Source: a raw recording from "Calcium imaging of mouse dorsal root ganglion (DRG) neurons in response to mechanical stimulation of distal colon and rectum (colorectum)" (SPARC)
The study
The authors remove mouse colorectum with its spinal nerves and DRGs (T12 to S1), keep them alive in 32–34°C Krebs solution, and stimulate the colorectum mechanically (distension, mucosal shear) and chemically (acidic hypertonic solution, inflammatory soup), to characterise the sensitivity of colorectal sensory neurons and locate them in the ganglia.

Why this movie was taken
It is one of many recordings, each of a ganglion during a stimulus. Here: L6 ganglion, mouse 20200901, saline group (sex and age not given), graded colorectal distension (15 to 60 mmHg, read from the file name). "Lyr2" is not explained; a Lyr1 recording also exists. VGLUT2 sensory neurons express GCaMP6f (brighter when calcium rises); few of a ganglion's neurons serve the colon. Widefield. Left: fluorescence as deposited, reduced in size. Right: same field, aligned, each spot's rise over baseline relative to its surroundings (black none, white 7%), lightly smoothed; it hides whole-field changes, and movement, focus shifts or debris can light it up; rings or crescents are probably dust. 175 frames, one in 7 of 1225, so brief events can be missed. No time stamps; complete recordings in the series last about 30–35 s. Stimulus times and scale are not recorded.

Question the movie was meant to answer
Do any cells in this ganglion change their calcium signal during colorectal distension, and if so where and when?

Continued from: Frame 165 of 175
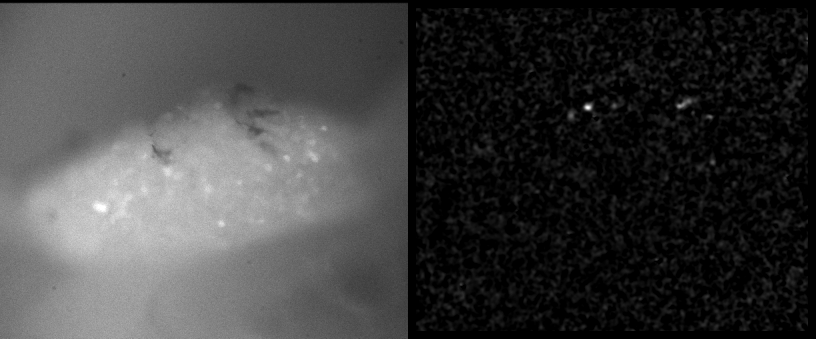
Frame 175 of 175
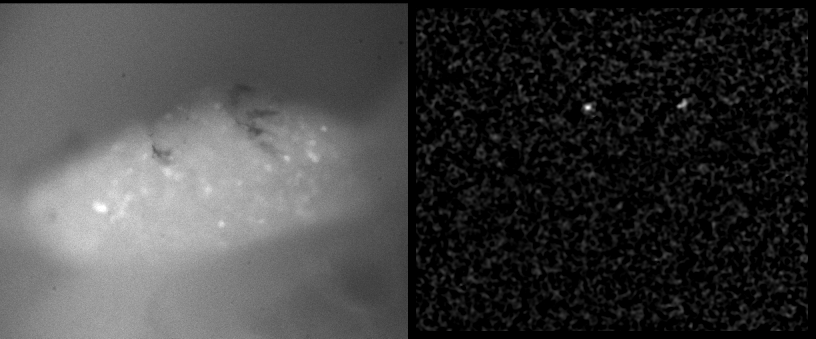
The ganglion ends the recording with no clear new firing. The second neuron, mid-ganglion toward the margin opposite the pigment, stays at background for about 1.8 s if the recording lasts 30–35 s, so its fourth bout has ended. The soft patch at the upper-margin neuron's own site fades within about half a second, as calcium clearance after a few spikes would.

The compact spot between the pigmented patches remains bright to the last frame, now roughly 7 s after it last strengthened, although it has eased by about a third from its peak. A separate small cell with slowly falling calcium is possible, but a bright particle or process on the capsule fits equally well. Among the bright somata near the end opposite the brightest cell, the weak spot fades after about half a second. The streak by the larger pigmented patch shortens only in the noisier last frame.

Overall, two neurons, and perhaps a third smaller source, probably changed their calcium repeatedly. The ganglion itself moved in four growing steps, a likely imprint of the graded distension. The upper-margin neuron's strong first bout began with the first of these, but its later rises and the second neuron's four bouts did not follow them closely, so a pressure response is likely for that first bout and unproven for the rest.

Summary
Stretching the colorectum normally depolarises afferent endings. Spikes reach the ganglion, calcium enters the soma through voltage-gated channels, and GCaMP6f brightens until pumps and mitochondria clear it. Most of this ganglion stayed quiet, but the ganglion itself moved in four growing steps (about frames 8–31, 40–64, 73–97 and 106–129, from about a tenth of a soma width to nearly two). Each lasted about 4–5 s if the recording lasts 30–35 s. An L5 ganglion from another mouse moves at nearly the same times during distension, and an L1 ganglion during shear does not, so the steps probably mark the four pressures. An earlier protocol used 5-s steps of 15, 30, 45 and 60 mmHg (PMC6513768).

An upper-margin neuron beside the smaller pigmented patch brightened from about frame 7, peaked near 18–20, eased by about a fifth and faded after frame 36. Weaker rises came at the same site around frames 62–69, 80–91, 121–129, 146–157 and 161–169. A second neuron, mid-ganglion toward the opposite margin, rose and decayed four times (about frames 49–74, 77–95, 101–119 and 131–162). A small third spot near the bright somata at the end opposite the brightest cell flickered repeatedly at up to 3% and may be another neuron.

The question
Yes, at least two cells changed their calcium, but only part of this looks like a distension response. The upper-margin neuron's largest bout began with the first step and faded after it ended. In the companion Lyr1 recording the same site brightens strongly in the first, second and fourth step periods, so it is the best distension candidate. In this movie, though, its later rises were weak, and two came after the last step. The second neuron's first two bouts fell within steps 2 and 3, after delays of about 1.5–1.8 s and just under a second; its last two began just after steps 3 and 4 ended. It was silent in Lyr1, so it is active but not shown to follow pressure. The late compact spot between the pigmented patches (frame 175) is a separate source about half a soma in area, and the streaks by the larger patch are not soma-shaped. Pressure was not recorded with the images, so no threshold can be assigned.

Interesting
1. The ganglion's movement may serve as a stimulus clock. I am fairly confident, because the timing recurs in another mouse and is absent with shear. Recording pressure together with the images would confirm it.

2. The upper-margin neuron fired most in the first, smallest step here but strongly in later ones in Lyr1. It could be a low-threshold muscular afferent whose ending adapts or desensitises, or the pull reaching it could differ between runs. My confidence is moderate. Repeated single-pressure holds with long rests, plus retrograde labelling from the colon, would test this.

3. The second neuron fired every few seconds, in and out of steps. It could be spontaneously active, fire after release, or serve another organ. Rhythmic gut contraction is less likely if the bath contained nifedipine, as in the earlier study (PMC6513768). My confidence in the repeats is high and in the cause low. A long recording without distension, then with the pelvic nerve cut, would separate these.

